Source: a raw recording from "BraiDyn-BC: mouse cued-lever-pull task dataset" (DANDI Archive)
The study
Water-restricted, head-fixed mice learned over 15 sessions to pull a lever with the right forelimb within 1 s of a tone and hold it for a water drop. The collection was made to relate cortex-wide activity to movement and to changes in behaviour during learning.

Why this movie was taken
It is one routine recording of many, not chosen for its content. Male VGluT1-Cre::Ai162 mouse VG1-GC#51, 124 days old, awake, training day 12. Wide-field view of the dorsal cortex through intact skull; GCaMP6s in excitatory neurons reports population calcium, not single cells. Olfactory bulbs at top, visual cortex at bottom, left hemisphere on the left. Left panel: blue-excited fluorescence, fixed contrast. Right panel: blue minus violet dF/F (-4.5% black to +24.6% white) against each pixel's 25th percentile in the clip; some blood-flow signal remains on vessels. Each frame averages 9 raw frames, about 0.3 s, blurring faster events; 0-59.4 s, no spatial scale. Tones with successful pulls: 3.9, 28.0, 37.5, 57.9 s; water: 4.3, 28.5, 37.9, 58.4 s. Other main pulls: 13.2-14.5, 43.5-45.3, 50.8-53.3 s, with brief ones between. Licks mostly accompany pulls.

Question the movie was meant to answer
Does activity across the dorsal cortex change around tones, pulls, licking and water, and if so where and when, and what happens between these events?

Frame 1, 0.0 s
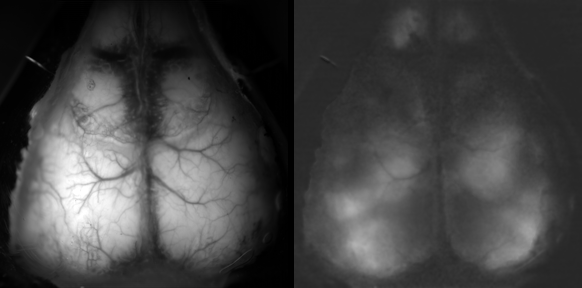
The dorsal cortex of this awake mouse is already active nearly 4 s before the first tone, and the activity is regional and roughly mirrored across the hemispheres. Calcium is raised over the posterior-lateral cortex, in and around the visual areas, and over a central parietal territory that probably includes limb and trunk somatosensory cortex. The left hemisphere has an additional lateral patch, and the olfactory bulbs are raised too, the left more strongly. Frontal motor cortex and the medial strip over retrosplenial cortex stay near their low baseline. This pattern could reflect spontaneous activity, sniffing, posture or small movements; one frame cannot separate these.

VGluT1-expressing excitatory neurons carry GCaMP6s, which brightens when spiking and synaptic input raise their calcium, so each region reports pooled cell bodies, dendrites and axons. The sensor decays slowly, so part of this signal may be left over from earlier activity. Callosal axons and shared thalamic and neuromodulatory input usually keep the hemispheres in step.

The task asks a trained mouse to turn a tone into a right forelimb pull, then lick for water. Crossed pathways predict a bias toward left forelimb motor and somatosensory cortex, but whole-body movement, licking and arousal could recruit both sides. The dark lines crossing the active areas follow vessels, where residual blood signal limits interpretation.

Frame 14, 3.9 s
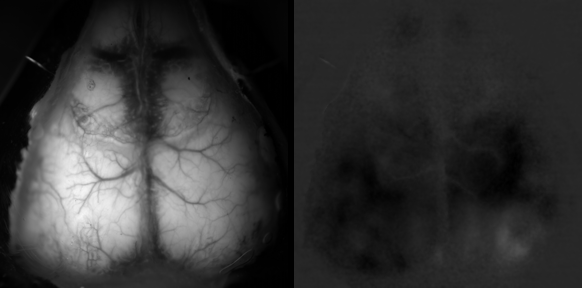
The cortex falls from its earlier active state into a quiet one before the tone. Excitatory populations in parietal and visual cortex lose most of their raised calcium by about 1.2-1.8 s, a pace that fits reduced firing followed by the sensor's slow decay. The areas do not switch off together: frontal motor cortex dips on both sides at 0.6-1.2 s, while posterior cortex is still active, then returns to near baseline. The left somatosensory territories sink below baseline from about 1.2 s and recover by 3.0 s, whereas the right ones, with a brief lateral rise at 1.5-1.8 s, sink from about 2.1 s and stay low. The left olfactory bulb dips from 1.5 s, deepest at 2.4-2.7 s. Such staggered lows, out of step between the hemispheres, suggest separate regional rhythms, perhaps with less movement or sensory input; residual blood signal could deepen them.

At 3.9 s, as the tone arrives, a patch of right visual cortex rises without a left counterpart. It was faintly raised at 3.3 s, so it probably began before the tone. Forelimb motor cortex shows no clear rise yet, leaving the coming pull without a visible preparatory signal at this resolution.

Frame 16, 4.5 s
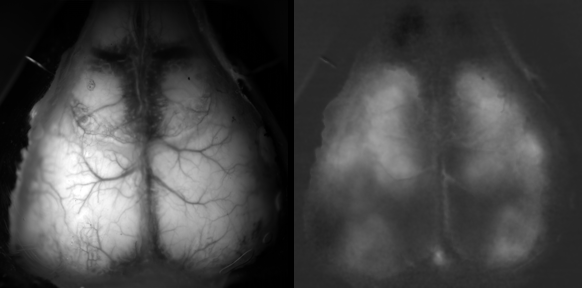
The dorsal cortex switches from quiet to broadly active as the mouse responds to the tone with a pull. By 4.2 s, excitatory populations in frontal motor and limb somatosensory cortex have risen on both sides, along with lateral, probably orofacial, cortex; by 4.5 s all are stronger. The left sensorimotor band is fuller and more continuous toward parietal cortex, a modest bias consistent with crossed control of the right forelimb. The bilateral spread suggests that posture, licking and arousal also contribute. Lever movement and licks both start at 4.0 s and water arrives at 4.3 s, so averaging and slow GCaMP6s kinetics leave pull, lick and reward signals overlapping.

Recruitment is selective: medial retrosplenial cortex and a belt between somatosensory and visual areas stay low. Left visual cortex now joins the right, perhaps through arousal or movement-related input. The olfactory bulbs do not join at first; they stay slightly below baseline, the left a little more. The bright midline sinus probably carries residual blood signal, or brain motion out of the imaging plane.

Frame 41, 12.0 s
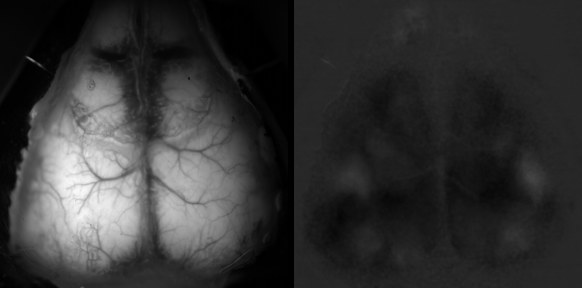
The cortex keeps its limb areas active for as long as the mouse works the lever, then winds down into another quiet state. Frontal motor cortex fades first, although the lever is still held: it falls from about 5 s, nears baseline by 8.4 s and dips below it on both sides at 10.8 s. Visual cortex is still strong at 5.7 s, then falls. Limb and trunk somatosensory cortex stays active through the long hold (4.0-9.1 s, with licks to 9.3 s). It drops to about half, stays there around a second short pull (9.7-9.9 s), and returns to near baseline by 11.1 s. This fits continuing limb and postural input during the hold, with drinking inseparable from it.

The left bias was short-lived: right somatosensory cortex fills in by 5.7 s, briefly exceeds the left, and the two sides stay nearly even. This fits an early crossed pull component giving way to bilateral body signals.

The olfactory bulbs climb above baseline, build to 10.8 s, more on the left, then fade, possibly with renewed sniffing. From about 11 s paired lateral patches, perhaps whisker or auditory cortex, appear without a tone, and they are still active at 12.0 s while most surrounding cortex lies below baseline. The midline sinus signal has also subsided.

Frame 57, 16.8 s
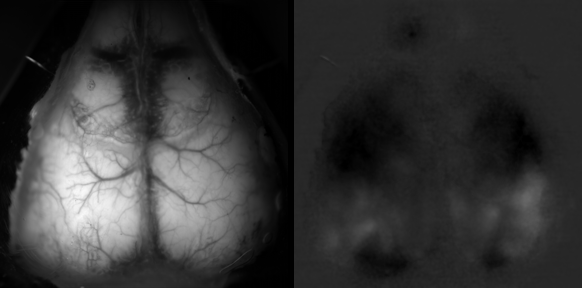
The cortex repeats much of its task-related sequence around an uncued, unrewarded pull (13.2-14.5 s), so neither tone nor water is needed to produce it. Lateral and visual populations rise first, from about 12.3 s, more in the right lateral patch. By 12.9 s, as licking starts and just before the lever moves, frontal motor cortex joins on both sides; licking therefore limits how far this frontal rise can be read as preparation for the pull. By 13.5 s activity spans motor and limb somatosensory cortex, and by 14.4 s it concentrates in limb and trunk territories as frontal cortex fades, consistent with command giving way to sensory feedback. Both hemispheres take part, without a clear left bias.

After release, limb cortex fades to half in about 1.4 s while posterior-lateral and visual populations brighten by 15.6-15.9 s, so this is a new recruitment, probably from arousal or whisker and postural input. The olfactory bulbs also peak, the left more strongly. By 16.8 s lateral sensorimotor cortex and the left bulb lie below baseline. Limb activity outlasts this release about as long as it outlasted the release of the rewarded pull, so the longer rewarded response reflects the longer hold and need not be due to water.

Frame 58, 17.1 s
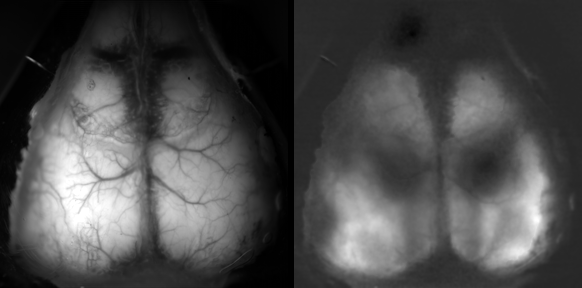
The cortex switches from quiet to widely active within one 0.3 s step, with no tone, water, lever movement or lick recorded. Excitatory populations in visual and posterior-lateral cortex rise most, including a posterior visual patch on each side that was below baseline at 16.8 s. Frontal motor cortex rises with them on both sides, and medial retrosplenial cortex, low during the first rewarded pull, now joins. Limb and trunk somatosensory cortex stays near baseline, lowest on the right, so this is not the full pull pattern.

Near-simultaneous recruitment of distant areas suggests a shared drive, such as an arousal surge, an unlogged sensory event or a spontaneous cortex-wide event. The lever and lick sensors are silent and body movement is below average, which argues against a pull; whisking or small facial movement remains possible. The speed favours neuronal calcium over slower blood-flow change, and the midline sinus stays low. The left olfactory bulb dips further, opposite to the cortex.

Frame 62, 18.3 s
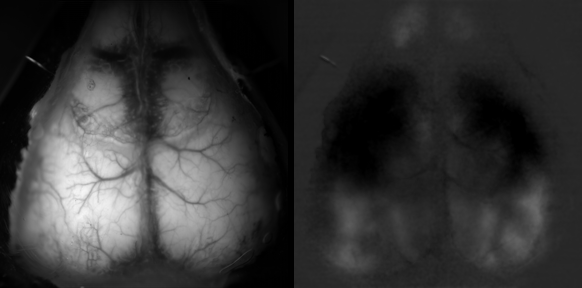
The cortex-wide event ends in under a second and gives way to a deep, bilateral low in sensorimotor cortex. Activity peaks around 17.4 s. Frontal populations then fade while limb cortex, quiet at onset, rises modestly by 17.4-17.7 s, more on the left; no lever movement or lick accompanies it, so feedback from a pull is unlikely. By 18.0 s lateral frontal and orofacial-whisker territories are below baseline, while a medial motor strip holds out on both sides; by 18.3 s that strip has faded too, and the lateral low reaches the display floor.

A fall this fast suggests firing nearly stopped together, leaving the sensor to decay, probably a synchronized low-activity phase like those of quiet wakefulness. The uncorrected fluorescence falls just as far, so the blood-flow correction did not create this low, and the most active posterior areas stay moderately raised. This return to the low of 16.8 s favours a transient event over sustained arousal. The olfactory bulbs again oppose the cortex, rising by 17.7 s.

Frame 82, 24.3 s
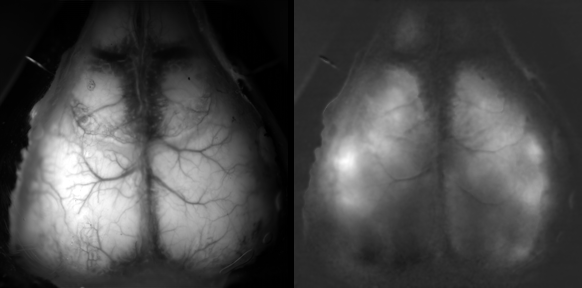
The cortex passes through two movement-linked waves separated by a quiet phase, each around a brief lever pull without tone or water. Sensorimotor populations climb from their low at 19.2 s, as licks begin, and frontal motor, lateral and limb cortex peak together at 19.8 s with the first pull (19.4-19.8 s), frontal, forelimb and lateral cortex more strongly on the left. By 20.4 s frontal cortex has lost about two thirds of its peak while limb-trunk and posterior-lateral cortex remain active, so even a short pull shows the order of early frontal fading and lingering body input. This fades by 21.3 s. Left visual cortex then sinks to the display floor from 21.6 s and the right joins at 22.2 s, while sensorimotor cortex stays near baseline, the reverse of 18.3 s, so these lows belong to regional networks rather than to a cortex-wide silence.

From 23.1 s, with the second pull (23.1-23.5 s), frontal motor and lateral somatosensory populations rise together. They keep strengthening to 24.3 s, after the lever is released, most in a left lateral patch that is probably whisker or secondary somatosensory cortex. Licks at 24.1-24.3 s fall on this peak, so mouth, face or whisker movement probably prolongs it. Left visual cortex recovers only briefly and is back near baseline by 24.3 s.

The bulbs rise with cortex at 20.4 s and the left dips with it at 22.2 s, so the opposition noted earlier is not a consistent rule.

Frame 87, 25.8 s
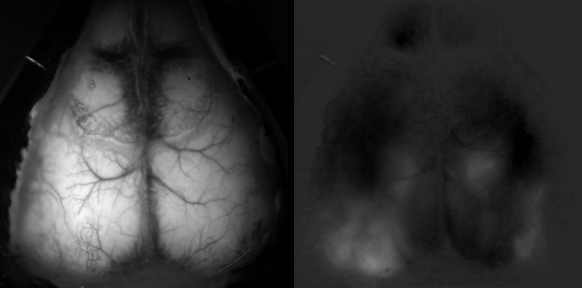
The wave that began with the brief pull and licks moves from front to back and then collapses into another deep sensorimotor low, without a tone or water. Frontal motor and lateral somatosensory populations hold their peak through 24.6 s, about a second after the lever was released, and then fade together. Meanwhile left visual cortex climbs from near baseline and peaks near 25.2 s, as the front nears baseline, so posterior cortex is newly recruited rather than left glowing by slow sensor decay. This resembles the order after the earlier uncued pull, suggesting that body movement or arousal can set off the sequence.

By 25.8 s lateral sensorimotor cortex is at or near the display floor on both sides. Firing there probably dropped sharply, with possible delayed blood-flow residue. A medial limb-trunk or parietal patch outlasts its surroundings, more strongly on the right.

The posterior cortex is lopsided: left visual cortex stays raised while right medial visual cortex falls below baseline, which a purely shared arousal drive would not explain. The left olfactory bulb also swings from raised to deeply low, possibly with changed sniffing.

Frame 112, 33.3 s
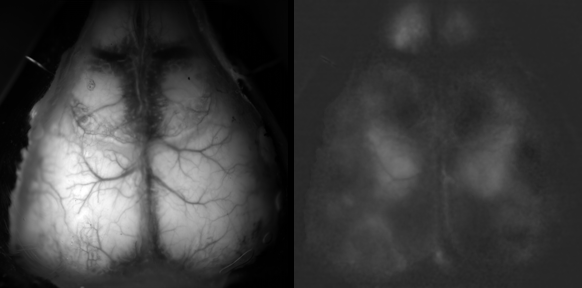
The cortex runs its pull sequence again around the second rewarded trial, now from a different starting state. Frontal motor and lateral sensorimotor populations are moderately active at 27.0 s but fall slightly below baseline by 27.9 s, just before the tone, so that activity cannot be read as preparation. At 28.2 s, with the first lever movement and licks, frontal and lateral cortex rise while limb-trunk cortex does not yet follow. Visual cortex meanwhile falls to a deep low, mainly on the left.

By 29.4 s, after water, frontal, orofacial and limb-trunk cortex are strongly active on both sides. The left medial limb patch is brighter, a crossed bias that here lasts through the whole pull and evens out only after release. Frontal cortex fades first, while limb-trunk cortex stays high through 32.1 s and is still raised at 33.3 s. The lever is held and the mouse licks until about 32.8 s, so this activity matches the duration of the hold, with limb, postural and drinking input overlapping.

Visual cortex recovers only weakly, so strong visual recruitment is not a fixed part of the response. The bulbs climb from the left-sided low to a sustained rise, as after the first reward. The midline sinus brightens and then fades, probably from blood-flow residue.

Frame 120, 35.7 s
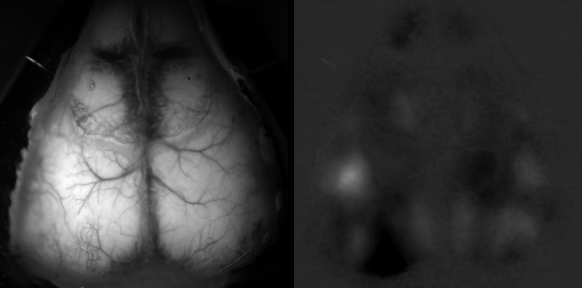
The cortex ends its post-reward state by passing activity from limb to posterior areas, then to a small lateral patch. Limb-trunk populations briefly strengthen at 33.6 s, more on the right, so new input arrives rather than only old calcium decaying. They then fade, frontal motor cortex dips on both sides, and left visual and right posterior-lateral cortex stay high through 34.8 s. This again resembles the front-to-back order seen earlier.

By 35.4 s left visual cortex has collapsed, its medial part to the display floor. Firing there probably fell abruptly and locally, since right visual cortex is spared. Meanwhile a left lateral territory, below baseline at 34.5 s, becomes the brightest region; its right counterpart is weaker. With no tone or main pull, right-whisker input to barrel cortex is a plausible guess, as is spontaneous activity. Paired posterior-medial strips, perhaps retrosplenial or medial visual cortex, rise modestly. The bulbs swing from raised to low, most on the left, possibly with changed sniffing.

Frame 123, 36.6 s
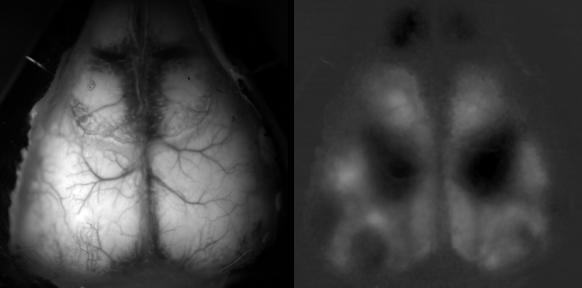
The cortex produces another abrupt, bilateral event without a tone, water, lever movement or lick, closely resembling the one at 17.1 s. By 36.0 s, visual and posterior-lateral populations surge together, including the left visual cortex that was at the display floor 0.3 s earlier. Frontal motor cortex is only faintly active then, along a medial strip, and peaks near 36.3 s as visual cortex fades, so this wave runs from back to front, opposite to the order after pulls. Medial retrosplenial territory joins moderately.

Limb-trunk somatosensory cortex stays out of the event and sinks on both sides, deepest on the right by 36.6 s. This argues against strong limb feedback. Before blood-flow correction the limb signal is only 1-2% below baseline, so much of the depth comes from the correction, and active silencing by local inhibition is no more than a possibility. The bulbs stay low, as at 17.1 s. Recurrence of the pattern favours a stereotyped spontaneous or arousal-linked state. The visual burst is brief: its left core is already back near baseline, perhaps the rebound from a synchronized silence.

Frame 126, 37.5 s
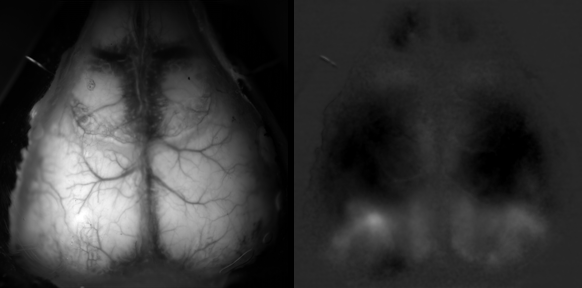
The cortex ends its spontaneous event in a sensorimotor low, and the tone at 37.5 s finds it in this state. Frontal motor populations and the paired lateral patches fade by 37.2 s. The low that began in limb-trunk cortex then widens into lateral, probably orofacial and whisker, territory on both sides and reaches the display floor. In the lateral territory the uncorrected fluorescence falls almost as far, so firing there probably stopped nearly together, as after the 17.1 s event. In limb-trunk cortex it stays within about 1% of baseline, so that part of the low rests largely on the blood-flow correction. No preparatory motor rise is visible before this cued pull.

Posterior cortex behaves differently. Right visual cortex dips at 36.9 s and recovers, while left visual cortex brightens again by 37.2 s, then narrows to a focus at its anterior edge, perhaps a higher visual area, as its posterior-medial part falls below baseline. This second rise precedes the tone and follows no deep visual low, so rebound from silence cannot explain all the visual bursts; recurring local or thalamic drive is plausible. The bulbs partly recover.

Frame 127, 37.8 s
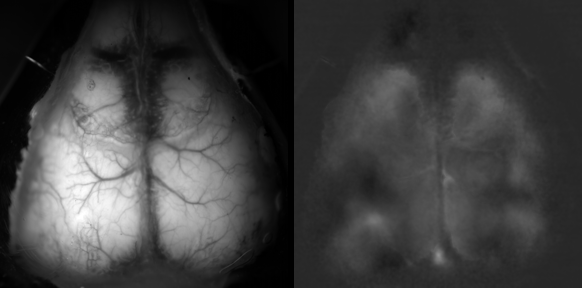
The cortex snaps out of its synchronized low into a pull state within one 0.3 s step of the tone. Frontal motor populations rise above baseline on both sides, and limb-trunk and orofacial territories climb from their low to slightly above baseline. Because these areas started so low, their rise cannot be leftover calcium. The licks (from 37.6 s) and the pull (from 37.7 s) have begun, so movement, perhaps with the tone, probably drives the renewed firing. Water at 37.9 s falls too close to this frame to exclude an early reward signal.

Frontal cortex looks strongest only because it started near baseline: limb territories rise by as much or more in this step, about 6-7%, so command and limb feedback cannot be ordered here, and there is no clear left bias. The rise is as large before blood-flow correction, so it is mainly neuronal.

Recruitment is uneven: patches just in front of visual cortex stay slightly low, deepest on the left, while the left visual focus fades. The left bulb remains low. Bright vessel edges and midline sinus probably reflect blood signal or brain motion.

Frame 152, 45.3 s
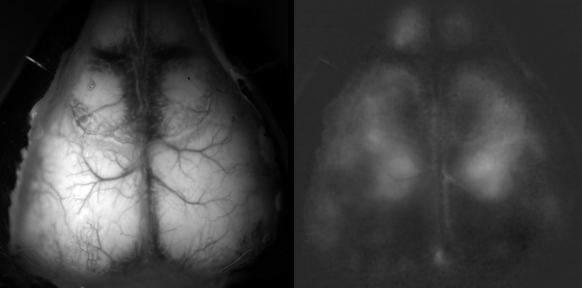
The cortex moves from pull into a limb-dominated state that lasts as long as the lever is held, quiets, then repeats the pattern with an uncued, unrewarded pull. By 39.0 s limb-trunk populations, probably including hindlimb cortex, are strongly active on both sides. They remain raised at 41.4 s, after frontal motor cortex has faded, and halve within about 1.3 s of release at 41.6 s, which ties them to the hold and its limb, postural and drinking input. The right side is brighter at 39.0 s, so the crossed left bias inferred after the first two rewards is not a reliable feature of pulling.

Visual cortex sinks meanwhile, first on the left and then moderately on both sides; the uncorrected fluorescence falls only about 1%, so part of this low is probably blood-flow residue.

At 42.9 s most cortex is near baseline, though right limb cortex stays partly raised, and no clear frontal rise precedes the 43.5 s pull. By 44.1 s frontal and limb populations are active again, and at 45.3 s, as the pull ends, limb cortex stays high, more on the right. Renewed activation without tone or water ties this pattern to movement. The midline sinus signal fades and partly returns with it, fitting blood signal or motion.

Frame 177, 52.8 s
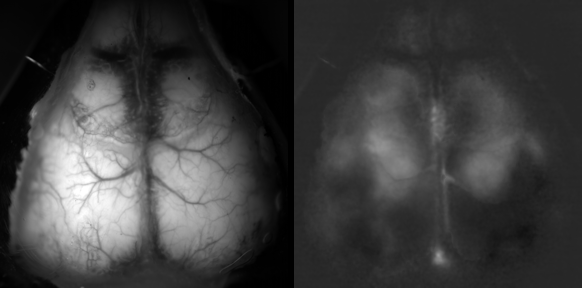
The cortex leaves the pull state quickly, produces a posterior burst that runs into a brief pull, sinks into a low, then returns to its movement pattern for another uncued, unrewarded pull. Limb-trunk activity halves within about 0.6 s of release and is nearly gone by 46.5 s. Release again ends it, as after the rewarded pulls, so this decline is no evidence for a drinking effect.

At 47.7 s visual and posterior-lateral populations fire strongly on both sides while limb cortex lies near or below baseline, resembling the events at 17.1 and 36.0 s. Frontal motor cortex joins at 48.0 s, so the wave runs from back to front. A brief lick and pull follow at 48.2-48.4 s, and limb cortex rises modestly only at 48.9-49.2 s, so the surge cannot be limb feedback; arousal, shared thalamic drive or an early stage of the movement is plausible. By 49.8 s sensorimotor cortex is in a deep bilateral low that is only partly lifted at 50.4 s, with no visible preparation 0.4 s before the pull, while right visual cortex stays active.

At 50.7 s, as the lever moves, frontal and lateral cortex rise while limb-trunk cortex is still near or below baseline, so the motor areas lead here. By 51.6 s all are active. At 52.8 s, with the lever still held, frontal activity has weakened but limb cortex remains high, fitting sustained body feedback. It is fuller on the left, reversing the last pull's bias. The bright midline sinus probably reflects blood signal or motion.

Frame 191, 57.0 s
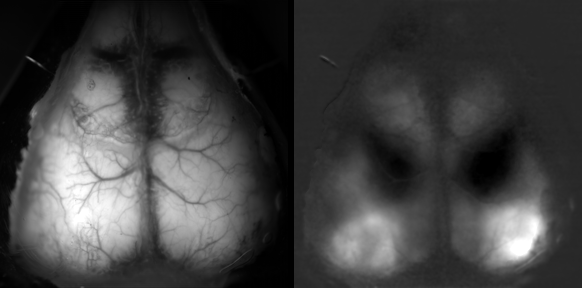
The cortex leaves the pull state and settles into a strong posterior, limb-silent pattern before the next tone. Limb-trunk populations are still raised at 53.4 s, just after release, and fade gradually, to about half by 55.2 s on the two sides together, no faster than after the rewarded pulls. Activity then spreads through lateral and posterior cortex from 54.9 s, and by 55.5 s visual populations fire strongly, more on the right. Medial frontal motor cortex and a left lateral patch join by 56.1-56.4 s, giving the back-to-front order seen near 36 s. Visual cortex weakens but stays raised, then brightens again by 57.0 s, so this second burst is renewed drive, not rebound from silence.

Between 55.5 and 56.4 s limb-trunk cortex drops, to the display floor on the right and just below baseline on the left, with the left following by 57.0 s. Before blood-flow correction the signal is only about 1-2% below baseline, so the depth probably owes much to a blood-volume change after the pull. The active neighbours still show that limb cortex is left out of the event; reduced body input or local inhibition is plausible. The bulbs, raised to 55.5 s, fall as frontal cortex rises. With no tone, lever movement or lick, arousal or thalamic drive probably contributes.

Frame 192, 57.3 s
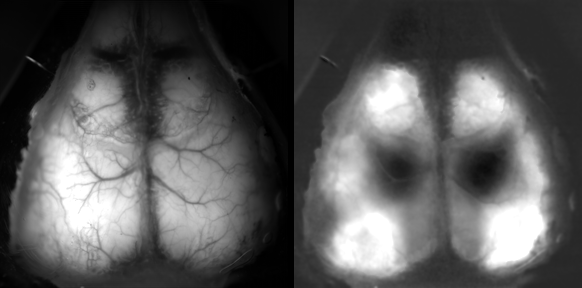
The cortex turns its posterior pattern into a powerful event across both hemispheres, about half a second before the 57.9 s tone and without water, lever movement or a lick. Excitatory populations in frontal motor cortex go from weakly raised to the top of the display range within one 0.3 s step, most intensely on the left. Visual and lateral, probably whisker and orofacial, cortex surge with them, and medial retrosplenial cortex rises moderately. Such speed points to synchronous firing, while the low midline sinus argues against brain motion or a blood-flow surge.

Limb-trunk cortex stays low on both sides, deeper on the right. Its low is slightly shallower and narrower, perhaps from weak input or light scattered from active neighbours. Before blood-flow correction it lies 2-3% above baseline while its neighbours rise by about 15-20%, so limb cortex is clearly left out but not demonstrably silenced. This ring around a quiet limb core repeats the 17.1 and 36 s events, favouring a recurring arousal-linked or spontaneous state. The silent lever and lick sensors and low body movement make a pull or licking an unlikely cause; anticipation, whisking or facial movement remains possible. The bulbs stay low.

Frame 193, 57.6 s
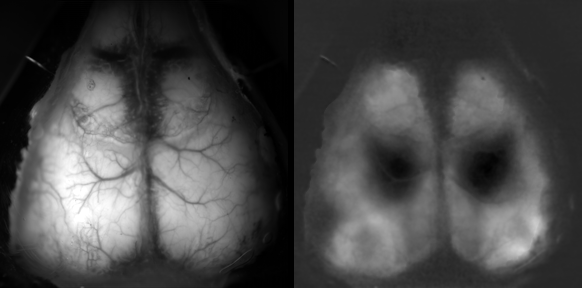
The cortex-wide event collapses about 0.3 s before the tone, so excitatory populations peak and fall without cue or reward. Frontal motor and visual cortex lose roughly half their raised signal in one 0.3 s step, and lateral cortex fades as much. So fast a drop in a slow sensor suggests that firing stopped almost together; the uncorrected fluorescence falls at the same pace, so the blood-flow correction does not produce it.

The decline is uneven. Left visual cortex fades most at its core, probably primary visual cortex, leaving a brighter surround that may be higher visual areas; on the right, the posterior-lateral edge persists. Medial retrosplenial cortex loses only about a fifth, so its activity is more sustained than the burst around it.

The limb-trunk low deepens and widens in the corrected signal, again most on the right. This gives no sign of limb feedback. The uncorrected limb signal is still about 1% above baseline, however, so the deepening reflects the blood-flow correction and does not show that firing fell further.

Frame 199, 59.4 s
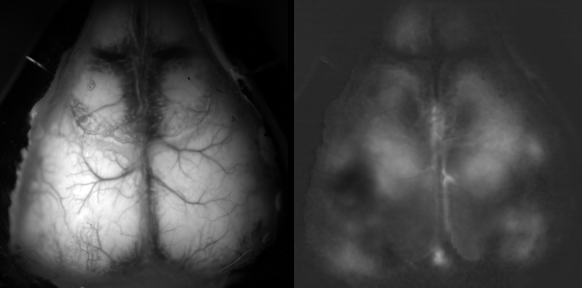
The cortex leaves its limb-quiet state after the tone and enters the movement and reward pattern again. By 57.9 s, as the tone arrives, frontal calcium has drained to near baseline and limb-trunk cortex is at the display floor of the corrected signal, though close to baseline before blood-flow correction. By 58.2 s, as licks and the pull begin, the limb low is filling while frontal motor cortex stays near baseline. Frontal and limb populations rise clearly on both sides only at 58.5 s, overlapping water at 58.4 s. This trial therefore does not support a consistent frontal lead, and pull, licking and reward cannot be separated.

Right posterior-lateral visual cortex strengthens from 58.5 s and peaks at 58.8 s, then fades as limb-trunk cortex strengthens through 59.1 s and stays high at 59.4 s, with frontal activity weakening. The held lever, with body or drinking input, probably sustains it. A left lateral territory, perhaps barrel or auditory cortex, stays out of the rise and lies slightly below baseline from 59.1 s, so recruitment remains selective. The bulbs rise, mainly the left, as after earlier rewards. The midline sinus brightens, probably from blood signal or motion.

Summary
The dorsal cortex of this trained mouse moves between regional networks of excitatory neurons rather than resting between trials. During pulls, frontal motor, limb-trunk somatosensory and lateral, probably orofacial, populations become active on both sides, whether the pull is cued and rewarded (4.5, 29.4, 37.8-39.0, 58.5-59.4 s), uncued (13.5, 44.1-45.3, 51.6 s) or brief (19.8 and 23.4 s). Frontal activity usually fades first, while limb-trunk cortex stays active for as long as the lever is held, probably through body feedback. It lasts for seconds after the first three rewards because those holds are long (to 9.1, 32.8 and 41.6 s). After release it halves in about 1.3-1.7 s in rewarded trials and 0.6-1.9 s in the main unrewarded pulls, so water makes no clear difference.

Between pulls, a different state recurs: visual, lateral and frontal cortex surge within about 0.3-0.6 s while limb cortex is left out (17.1, 36.0-36.3, 47.7-48.0, 57.3 s). At 18.3, 37.5 and 49.8 s, lateral sensorimotor cortex then sank to a deep low. Visual and lateral areas also changed independently, as at 35.7 s. GCaMP6s decay, frame averaging and residual blood signal limit exact timing and the reading of lows as silence.

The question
The movie answers this partly. Activity clearly changes around pulls, mainly in bilateral frontal, limb-trunk and lateral cortex (4.5, 29.4, 37.8, 45.3, 59.4 s). Uncued pulls show that neither tone nor water is required. A tone response cannot be isolated, licking and water overlap with pulling, and the duration of limb activity follows the hold. No consistent preparation or left bias for the right forelimb appears. Frontal cortex leads limb cortex at some onsets (28.2, 50.7 s) but not at others (37.8, 58.2 s). Between listed events the cortex is very active, with posterior-frontal surges (17.1, 36.3, 48.0, 57.3 s), lows (18.3, 25.8, 49.8 s) and local patches (35.7 s). One session cannot show learning.

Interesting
1. Limb cortex is left out of the posterior-frontal surges. No lever movement or lick accompanies the onset of any of the four, and body movement is below average, although a brief pull follows one at 48.3 s. This could be a spontaneous or arousal-linked state with reduced limb input. I am confident that the pattern recurs, but not of its cause. The limb low is much shallower before blood-flow correction, near baseline at 37.5 and 57.3-57.9 s, and such corrections can be hard to implement accurately (PMC12119086), so active suppression is not shown. In another recording of this mouse at rest, brief frontal and visual bursts also recur without pulls, though limb cortex often joins. Pupil, whisker and body video, with electrical recordings from limb cortex, would test it.

2. Left visual cortex fell to the display floor by 35.4 s while right visual cortex was spared and a left lateral patch brightened, then surged by 36.0 s. The low is present before blood-flow correction too. This may reflect local thalamocortical switching or one-sided sensory input. The event is clear, but its mechanism is a guess. Sensory mapping, whisker video and paired thalamic-cortical recordings could separate these.

3. The olfactory bulbs, especially the left, swing between raised and low, rising after several rewards and staying low in most surges. Changed sniffing is plausible, with low to moderate confidence, because the relation to cortex varies. Airflow recording with blood-signal and GFP controls would test it.

